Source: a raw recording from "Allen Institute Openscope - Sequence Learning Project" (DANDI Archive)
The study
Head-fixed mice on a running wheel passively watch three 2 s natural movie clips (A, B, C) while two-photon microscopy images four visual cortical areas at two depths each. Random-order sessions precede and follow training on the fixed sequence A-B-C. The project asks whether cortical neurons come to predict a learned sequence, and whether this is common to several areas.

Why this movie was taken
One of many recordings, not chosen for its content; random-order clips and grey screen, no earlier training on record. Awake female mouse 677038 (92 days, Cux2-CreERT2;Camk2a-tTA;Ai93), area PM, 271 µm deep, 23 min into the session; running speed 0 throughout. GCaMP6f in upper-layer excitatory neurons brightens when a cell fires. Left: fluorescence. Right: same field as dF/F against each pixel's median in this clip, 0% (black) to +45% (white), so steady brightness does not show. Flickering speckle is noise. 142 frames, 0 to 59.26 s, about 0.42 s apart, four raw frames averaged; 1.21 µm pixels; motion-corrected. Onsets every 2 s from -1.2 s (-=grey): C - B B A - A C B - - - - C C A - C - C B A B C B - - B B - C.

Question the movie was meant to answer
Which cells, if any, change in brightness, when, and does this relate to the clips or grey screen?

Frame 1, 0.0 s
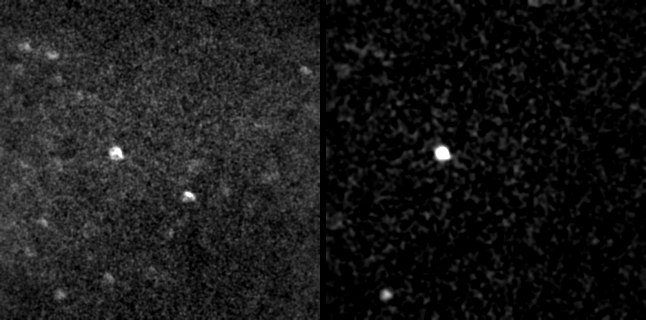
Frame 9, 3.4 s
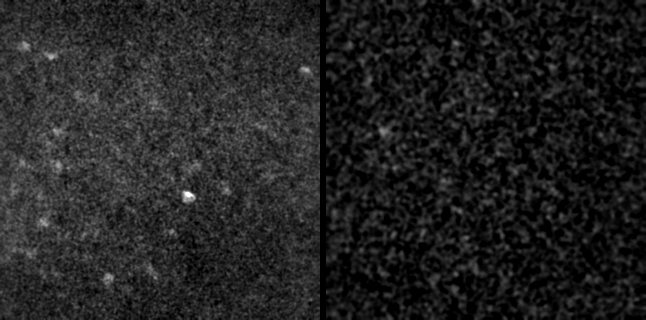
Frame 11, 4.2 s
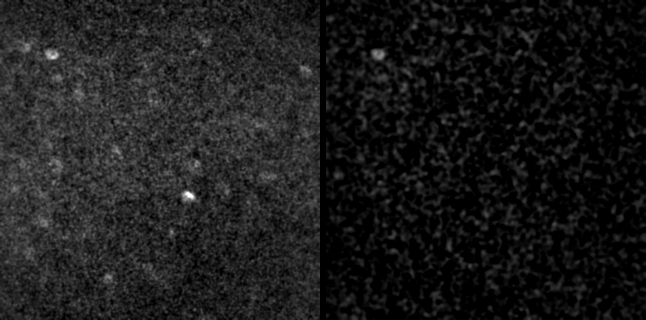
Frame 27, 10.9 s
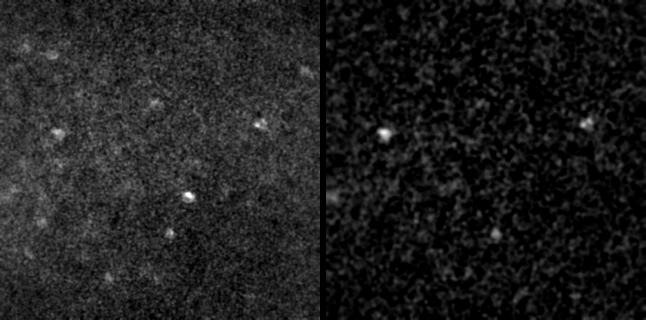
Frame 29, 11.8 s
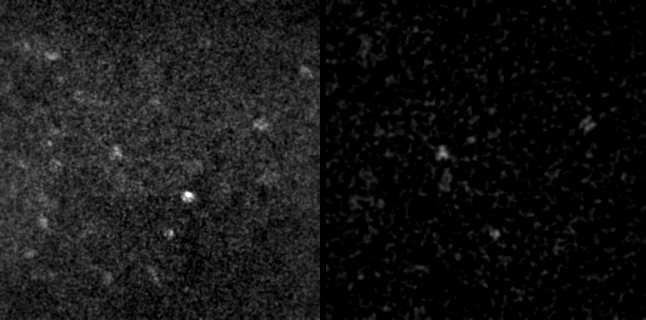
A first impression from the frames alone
One PM neuron answers all seven testable C clips with a steady onset, but response duration varies. Seen: the soma rises 0.5-0.9 s into each C whose start was recorded, whether C follows A, B, C or grey. It was already active 1.2 s into the opening C. It resets to baseline between the back-to-back C clips. The signal is nearly gone 1.7 s into C at 26.5 s, but about half up 1.9 s into C at 14.7 s. Inference: one scene may trigger the cell, while gaze, arousal or local inhibition sets how many spikes follow. Firing this regular is unusual in an otherwise unreliable field and needs no learned sequence.

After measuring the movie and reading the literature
One neuron fires at each showing of clip C
In one minute of recording, a single neuron in a mouse's visual cortex lit up on all six showings of one film clip that were recorded from their start for long enough, about 0.7 s in each time, with a strength that varied about twofold.

One neuron in this PM field answers clip C on 6 of 6 presentations recorded from onset for long enough, and was already active in the opening C. At the same threshold it answers 1 of 23 others: a weak 15% event in one of four A clips, with none in 8 B and 11 grey. Allowing for picking the best of 16 cells and three clips, shuffled labels reach this with p=0.0006. C works after A, B, C and grey, so neither a learned sequence nor a grey-to-movie transition is needed.

What must be said first against the reader's second claim: duration that varies on its own is not established. The raw numbers are right: one trace is nearly flat 1.7 s into C, another about half up at 1.9 s. Over the whole soma, widths do spread more than one fixed shape allows, and follow strength. But the display clips the brightest pixels and each frame averages 0.42 s. In pixels that never clip, the spread is ordinary (p=0.12-0.15), and a common shape with small latency shifts fits better than free durations. One measurement goes the other way: in those pixels the strongest trial lasts longer than the other five predict (p<0.001). So averaging and clipping could have produced much of the apparent variation, while they could not have produced the C preference: the image is steady and neighbouring somas and neuropil are flat, apart from one cell with its own event.

Seen, then, are a clip preference, an onset steady to about a frame (0.64-0.77 s in the common-shape fit) and a roughly twofold range of strength. The triggering scene, spike number, gaze, arousal and inhibition are untested, and one minute cannot show session-wide reliability.

It is the most reliable of 16 candidates here, but not unique: in two of five other movies, 2 of 62 cells answer four of four B, with smaller peaks, and 1 of 46 answers four or five of five A, though in a mouse already trained. The cell could not be located two weeks later.

The nearest paper opened, on mouse V1, describes movie episodes stable in time and variable in gain (PMC8397750); movie-selective cells are the rule in AM-PM (PMC10619982). What is left as new is another example in PM. No publication of this dataset was found.

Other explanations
1. Duration set separately on each trial (reader). For: whole-soma width spread (p about 0.0005); the 12.8 trial in never-saturated pixels (p<0.001). Against: in never-saturated pixels the width spread is ordinary (p=0.12-0.15), and a common shape with small latency shifts (AICc -308) beats free duration (-302). About 20%. Gaze, arousal or inhibition as cause: not measured, cannot be told apart.
2. Learned prediction. For: nothing. Against: random order, no earlier training on record, and response after any predecessor. About 2%.
3. Generic grey-to-movie onset. For: three of six C clips follow grey. Against: after grey, B (2.8, 52.9 s) gives about 10% and nothing, A (10.8 s) 15%, while C after C gives 65%. About 2%.
4. Motion, focus or neuropil. Against: shifts within 0.3 px, flat neighbours and neuropil. Under 1%.
5. Chance, or the best of many cells. For: one cell picked from 16 in one minute. Against: p=0.0006 with that selection included. About 2%.

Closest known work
Nearest: PMC8397750 (opened, passages read). Mouse V1 cells answer a repeated natural movie in short episodes (median about 0.6 s), stable in time but changing in gain. Same: brief, fixed-time response of variable strength. Differs: V1, 30 s movie, gain change stressed across weeks.
PMC10619982 (opened, passages read): 97% of LGN, V1 and AM-PM neurons are movie-selective, also in immobile mice; higher-area fields of about 0.7 s. Same: PM, passive. Differs: long movie; no single-trial reliability in the passages read.
PMC7018721 (opened, passages read): few highly responsive V1 cells carry a natural image, a few reliably active across trials. Differs: still images, V1.
PMC3873532 (not opened, search abstract): cat V1, natural scene animation gives precise, low-noise responses. Differs: intracellular, anaesthetised.
Left as new: only one more example, in PM, with these clips.

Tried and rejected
Calling the wider responses a real biological widening: withdrawn. The whole-soma spread (p about 0.0005) and its link to peak (r=0.80) weaken to p=0.12-0.15 and r=0.31 in never-saturated pixels.
Following the cell 14 days later: background aligns over much of the field, but not convincingly at the target (0.33; flipped images 0.20-0.38), so absence cannot be claimed.
Simple repetition suppression: C directly after C is larger (65 against 45%); one pair only.

